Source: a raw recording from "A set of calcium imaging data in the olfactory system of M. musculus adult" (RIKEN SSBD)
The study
In vivo two-photon GCaMP imaging at several levels of the adult mouse olfactory system, comparing activity under different nasal airflow conditions and during odors at several dilutions.

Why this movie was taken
It is one of many recordings, not chosen for what it shows and possibly uneventful. It films the olfactory bulb of a living mouse; the signal is thought to come from mitral/tufted cell dendrites in glomeruli (inferred). GCaMP (variant not recorded) brightens when calcium rises. Odor: valeraldehyde 1:100000, with periodic airflow, one artificial sniff per 0.6 s (all inferred). A companion recording uses continuous airflow. Both panels show the same 509 x 24 µm strip, 0.66 µm per pixel. Top: fluorescence, gray, lightly smoothed. Bottom: dF/F against the mean of 41-46 s, 4 µm blur: black no change, red +30%, yellow +80%, white +150% or more, blue -25%, cyan -50%. 188 frames, 0.106 s apart, each the mean of 3 scans, cover 41.0-60.8 s of a 315 s recording. Stimulus times are not recorded; the first of six odor presentations is inferred at about 48 s from other sampled trials. Detector offset is not subtracted, and motion and bleaching are not corrected.

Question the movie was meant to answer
Does calcium signal in this strip change with sniff-like airflow or with dilute odor, and if so, when and where?

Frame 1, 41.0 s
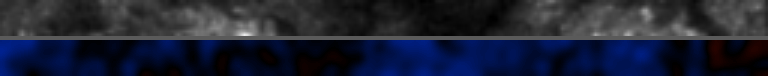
The olfactory bulb receives each odor through its glomeruli, balls of neuropil where axons of sensory neurons sharing one receptor type release glutamate onto mitral and tufted cell dendrites, while periglomerular and short-axon cells shape the response by inhibition. GCaMP, probably in those dendrites, reports the calcium that enters when they depolarize and fire. Airflow can drive this circuit without odor, since many olfactory sensory neurons are known to respond to mechanical pressure as well as to odorants, so each artificial sniff could pace the dendrites every 0.6 s. The experiment asks whether very dilute valeraldehyde adds to that rhythm, and in which glomeruli.

The strip crosses two brighter, mottled stretches of neuropil, probably parts of separate glomeruli, with a dim gap between them that may be cell-poor tissue, a vessel or weakly labelled neuropil. Before the inferred odor onset, calcium is low: most of the strip lies modestly below its own 41–46 s mean, and only small patches, chiefly at one end, sit slightly above it. A dip this widely shared would fit a trough between sniff-driven rises, but a small focus shift could also produce it, and one frame cannot show a rhythm.

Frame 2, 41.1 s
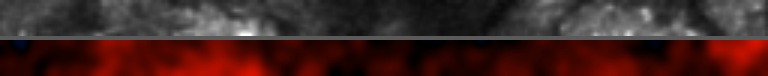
Calcium appears to rise together across much of the strip within about 0.1 s, as expected if a sniff-like air pulse has just driven sensory axons to release glutamate onto many mitral/tufted dendrites at once. Most of the tissue goes from slightly below its baseline mean to slightly above it. The gain is uneven: the GCaMP signal reaches roughly 15–25% above the mean in one bright neuropil stretch and in the neuropil at the far end, but only about 5–10% in the other bright stretch and the dim gap. That would fit glomeruli whose inputs differ in airflow sensitivity or latency, or in how strongly local inhibition restrains them.

A fast GCaMP could follow a burst of firing this quickly, and the tissue texture keeps its place, so sideways movement does not explain the rise; a small change of depth cannot be excluded from one step. Odor is unlikely, since its inferred onset is seconds away. A sniff-driven rise should decay and return about 0.6 s later.

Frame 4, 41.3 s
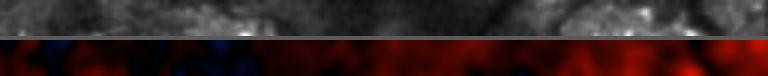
The two bright neuropil stretches fall out of step, suggesting that their dendrites follow the airflow at different phases. The second stretch catches up at 41.2 s, reaching about 15% above its mean while the stretch that led is still equally high. Within the next 0.1 s the leading stretch drops to its mean, while most of the second only eases to about 10% up and the far end stays near 15%. The second stretch's weaker signal at 41.1 s therefore partly reflected later timing.

In other work, glutamate input and calcium in different glomeruli follow each inhalation with latencies that vary by tens of milliseconds (PMC8059884), and periglomerular inhibition can also shape their timing. Either could separate these two, with inhibition perhaps ending firing early in the leading stretch. The staggered changes argue against one uniform focus shift. Only recurrence at 0.6 s would establish phase.

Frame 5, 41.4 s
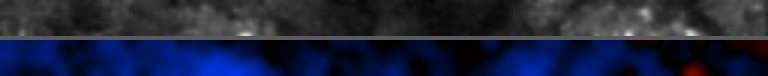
Calcium falls along nearly the whole strip within about 0.1 s, ending the rise seen since 41.1 s. The leading glomerular stretch, already near its mean, drops to roughly 10–20% below it. The second stretch goes from about 10% above to somewhat below its mean, and only a small focus beside the far end stays elevated. The gap between the stretches therefore persists while both fall, which fits a regional timing difference within one shared decline.

The shared part is probably the end of sniff-driven glutamate release, with dendrites repolarizing and clearing calcium. The leading stretch has now been falling since 41.2 s, so its decay takes at least 0.2 s, a plausible speed for a fast GCaMP, and the tissue texture stays in place. The dim gap falls less, and may carry out-of-focus signal from neighbouring neuropil. The surviving focus is probably a late-firing dendrite or cell, though one cycle cannot show that.

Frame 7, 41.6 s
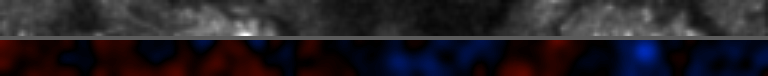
Calcium rebounds in the leading glomerular stretch after a trough shared by the whole strip, probably because a second sniff-like pulse has made sensory axons release glutamate again. The fall continued to about 41.5 s, with the leading stretch about 20% below its mean; within 0.1 s it climbs to slightly above. The second stretch recovers to above its mean only at its edge nearest the gap, while its middle, the gap and the far end stay slightly low. The same stretch therefore rises first again, which strengthens the idea that these dendrites differ in sniff phase.

Troughs and rises are each about 0.5 s apart, compatible with a 0.6 s cycle at this sampling, so airflow pacing gains support. Two cycles alone cannot exclude breathing movement at a similar rate. A bright spot in the second stretch is still well below its mean while its surroundings recover, which fits a structure with a later phase better than a change of focus.

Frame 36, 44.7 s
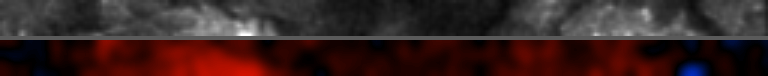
The glomerular circuit keeps cycling in a steady state, with calcium in its dendrites probably paced by the airflow. About five inferred sniff cycles have passed, and the leading stretch is again ahead, roughly 10–25% above its mean, while the second is only about 5–10% up and the far end near its mean. The latest cycle repeats the earlier order: the leading stretch rises first and has fallen almost to its mean by 44.3 s, when the second stretch and far end are still high. The strip then bottoms out at 44.5 s, and the leading stretch recovers first.

The recurrence near 0.6 s provides the test asked for earlier and favours fixed phase differences, probably from input latency or local inhibition. The lead is short, a few hundredths of a second on average. In a companion recording of the same strip under continuous airflow this rhythm is absent, which points to pulsed airflow rather than breathing movement as its cause. The dim gap's cycling could be out-of-focus neuropil. Before the inferred odor onset, this rhythm is the baseline.

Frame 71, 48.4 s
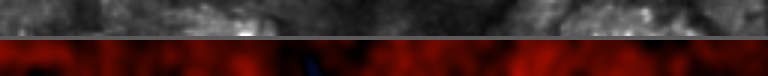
The glomerular circuit is still in its airflow-paced steady state, with no distinct odor response up to 48.4 s, just after the inferred onset. Over the latest cycles, calcium in the leading stretch peaks about 10–20% above its mean, falls over about 0.3 s to roughly 20% below at 48.1 s, and recovers within 0.2 s. By 48.4 s it is already declining while the second stretch is still 10–15% up, much as before. The trough is no deeper than earlier ones, so it gives no evidence of odor-driven inhibition.

Neuropil at both ends of the strip stays high after the leading stretch has fallen and recovers later. Late tissue on both sides argues against one wave crossing the strip and fits local differences in input latency or inhibition. Sideways movement is too small to explain it.

The odor may not yet have reached these receptors, or may be too dilute for them; later cycles must decide.

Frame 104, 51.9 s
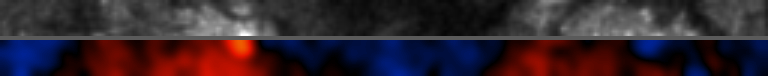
The strip gives a large, brief response, almost certainly to valeraldehyde, as receptor axons drive dendrites well beyond the airflow rhythm. Calcium leaps from 48.7 s, peaks near 48.95 s and again near 49.6 s, and is almost gone by 50.0 s. It is strongest in neuropil flanking the bright stretches: about 110% above the mean beyond the leading stretch, about 135% at its gap-side border, and 150% or more at the far end. The gap reaches about 60% and the second stretch 45–80%, while the core of the leading stretch only keeps cycling. The glomeruli most responsive to odor are therefore not those that follow airflow best. A companion recording under continuous airflow shows nearly the same map and two peaks, so pulsed odor could itself cause the doublet.

Afterwards the gap sinks about 20% below its mean from 50.3 s and hardly cycles for over a second, and the second stretch's edge also dips, as expected if input drops or inhibition outlasts the odor. A soma-sized round profile beside the leading stretch stays raised, cycling between about 10 and 35% up, probably a juxtaglomerular cell; such cells can respond at odor offset (PMC3578271). By 51.9 s both stretches are back in rhythm.

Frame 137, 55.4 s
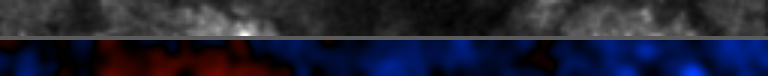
The airflow-paced rhythm persists, and the circuit is recovering from the odor at different speeds in different places. The dim gap regains its late rise by about 53 s and is again above its mean at 55.0–55.1 s, after the leading stretch has begun to fall, so its suppression was temporary. The round, soma-sized profile beside the leading stretch loses its sustained calcium: it still peaks near 35% at 52 s but falls below its mean in the trough at 55.3 s.

The leading stretch cycles as before, about 10–15% above its mean to about 20% below, and recovers first. The second stretch swings around a lower level, its middle peaking only about 5–10% up and falling to about 20% below, and neuropil at both ends stays roughly 5–10% down on average. Because the leading stretch is spared and the texture does not move sideways, uniform bleaching or drift is unlikely. Weaker receptor drive after the odor, lingering inhibition, or slow recovery of calcium or the indicator could each lower the others. No second odor response appears.

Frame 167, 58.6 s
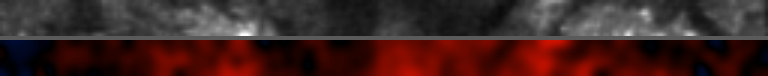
The glomerular circuit keeps its airflow-paced rhythm, and the second stretch has regained part of the activity lost after the odor. Its edge facing the gap peaks 15–20% above its mean, as high as before the odor, and the rest roughly 5–10%, with a trough near −20%. Far-end neuropil remains slightly low. Since one edge recovers while the far end does not, bleaching of the whole strip is unlikely; lasting differences in input, inhibition or indicator recovery fit better.

The timing difference shows here more in the decay than in the rise. After the shared trough at 58.3 s, the leading stretch and that edge recover almost together, both about 15% up by 58.5 s. Calcium in the leading stretch is already declining at 58.6 s, while the gap and edge stay high. Earlier inhibition or shorter input there could do this.

The gap again shows a full late phase, so its suppression after the odor has ended. A spot beside the second stretch, which rose strongly with the odor, stays low through most of the cycle; its place is unchanged, so reduced activity or slow recovery is likelier than displacement. No further odor response appears.

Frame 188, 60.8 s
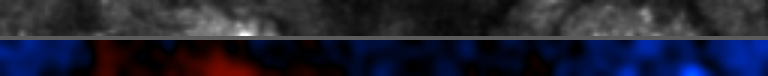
The glomerular circuit ends the record in the same airflow-paced rhythm, with calcium in the leading stretch again rising ahead of the second. The leading stretch's brighter part peaks about 13% above its mean at 60.3 s, and the second reaches 10–15% at 60.4 s. Both sink to nearly 20% below by 60.7 s; within 0.1 s the leading stretch is back above its mean while the second remains low. The near-simultaneous rise at 58.6 s was therefore not a lasting change in timing, and sparse sampling may have missed the lead.

Neuropil beyond the leading stretch has regained its late phase, staying slightly raised with the gap at 60.5 s, after the leading stretch has fallen. One spot at the second stretch's outer edge, strongly active during the odor, stays low, as does the far end on average.

Overall, calcium follows a sniff-like rhythm with short local delays, interrupted by one large odor response near 49 s and its aftermath. No second odor response appears by 60.8 s.

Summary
Each glomerulus pools sensory axons sharing one receptor type. Their glutamate depolarizes mitral and tufted dendrites, and local inhibition shapes the timing. Here GCaMP, probably in those dendrites, rises and falls every 0.60 s from 41.0 to 60.8 s, as expected if each artificial sniff drives airflow-sensitive axons. Two bright neuropil stretches, probably separate glomeruli, follow in order: the first leads by a few hundredths of a second.

From 48.7 s the odor adds a much larger response across most of the strip, peaking near 48.95 and 49.6 s and nearly gone by 50.0 s. It is strongest in neuropil flanking the bright stretches (about 110% to over 150% above the mean), moderate in the gap and second stretch (45–80%), and absent from the core of the leading stretch. Afterwards the gap sinks about 20% below its mean and nearly stops cycling until about 51.5 s, while a soma-sized profile beside the leading stretch keeps raised calcium for some 3–4 s. Neuropil that responded strongly, and the middle of the second stretch, later sit slightly low. Percentages are underestimates, because the detector offset is included.

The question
Yes to both. Calcium follows a rhythm matching the inferred sniff period along the whole strip and throughout, though it almost disappears in the gap just after the odor. The same strip under continuous airflow shows no such rhythm, and sideways tissue movement with each cycle is below 0.1 µm, so pulsed airflow is a better explanation than breathing. No airflow trace is available to confirm it.

Dilute valeraldehyde very probably causes the response at 48.7–50.0 s. The companion recording gives almost the same map at almost the same time, which argues against spontaneous activity or movement. Stimulus times are still inferred, and only one presentation is shown per recording; the remaining presentations and odor-free trials would settle it.

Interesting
1. Odor and airflow favour different neuropil: the core of the leading stretch has the strongest rhythm and the weakest odor response, while the most odor-responsive neuropil is weakly rhythmic. Receptors may differ in sensitivity to pressure and to valeraldehyde. High confidence in the pattern, moderate in the cause. Vary flow and odor separately, and image axons and dendrites together.

2. The odor response has two peaks about 0.6 s apart, and continuous airflow gives two peaks as well. Sniffs may gate the odor, but pulsed odor delivery could explain both recordings. High confidence in the pattern, low in the cause. Measure odor at the nose and shift sniff phase relative to odor onset.

3. After the odor, the gap is suppressed while a soma-sized profile stays active, in both airflow conditions. That profile may be a juxtaglomerular cell, some of which respond at odor offset (PMC3578271), and the suppression may reflect lingering inhibition or reduced glutamate input, which in other work accompanies most suppression (PMC8059884). High confidence in the pattern, low in the cause. Image glutamate and calcium together, identify the cell, and block GABA receptors locally.

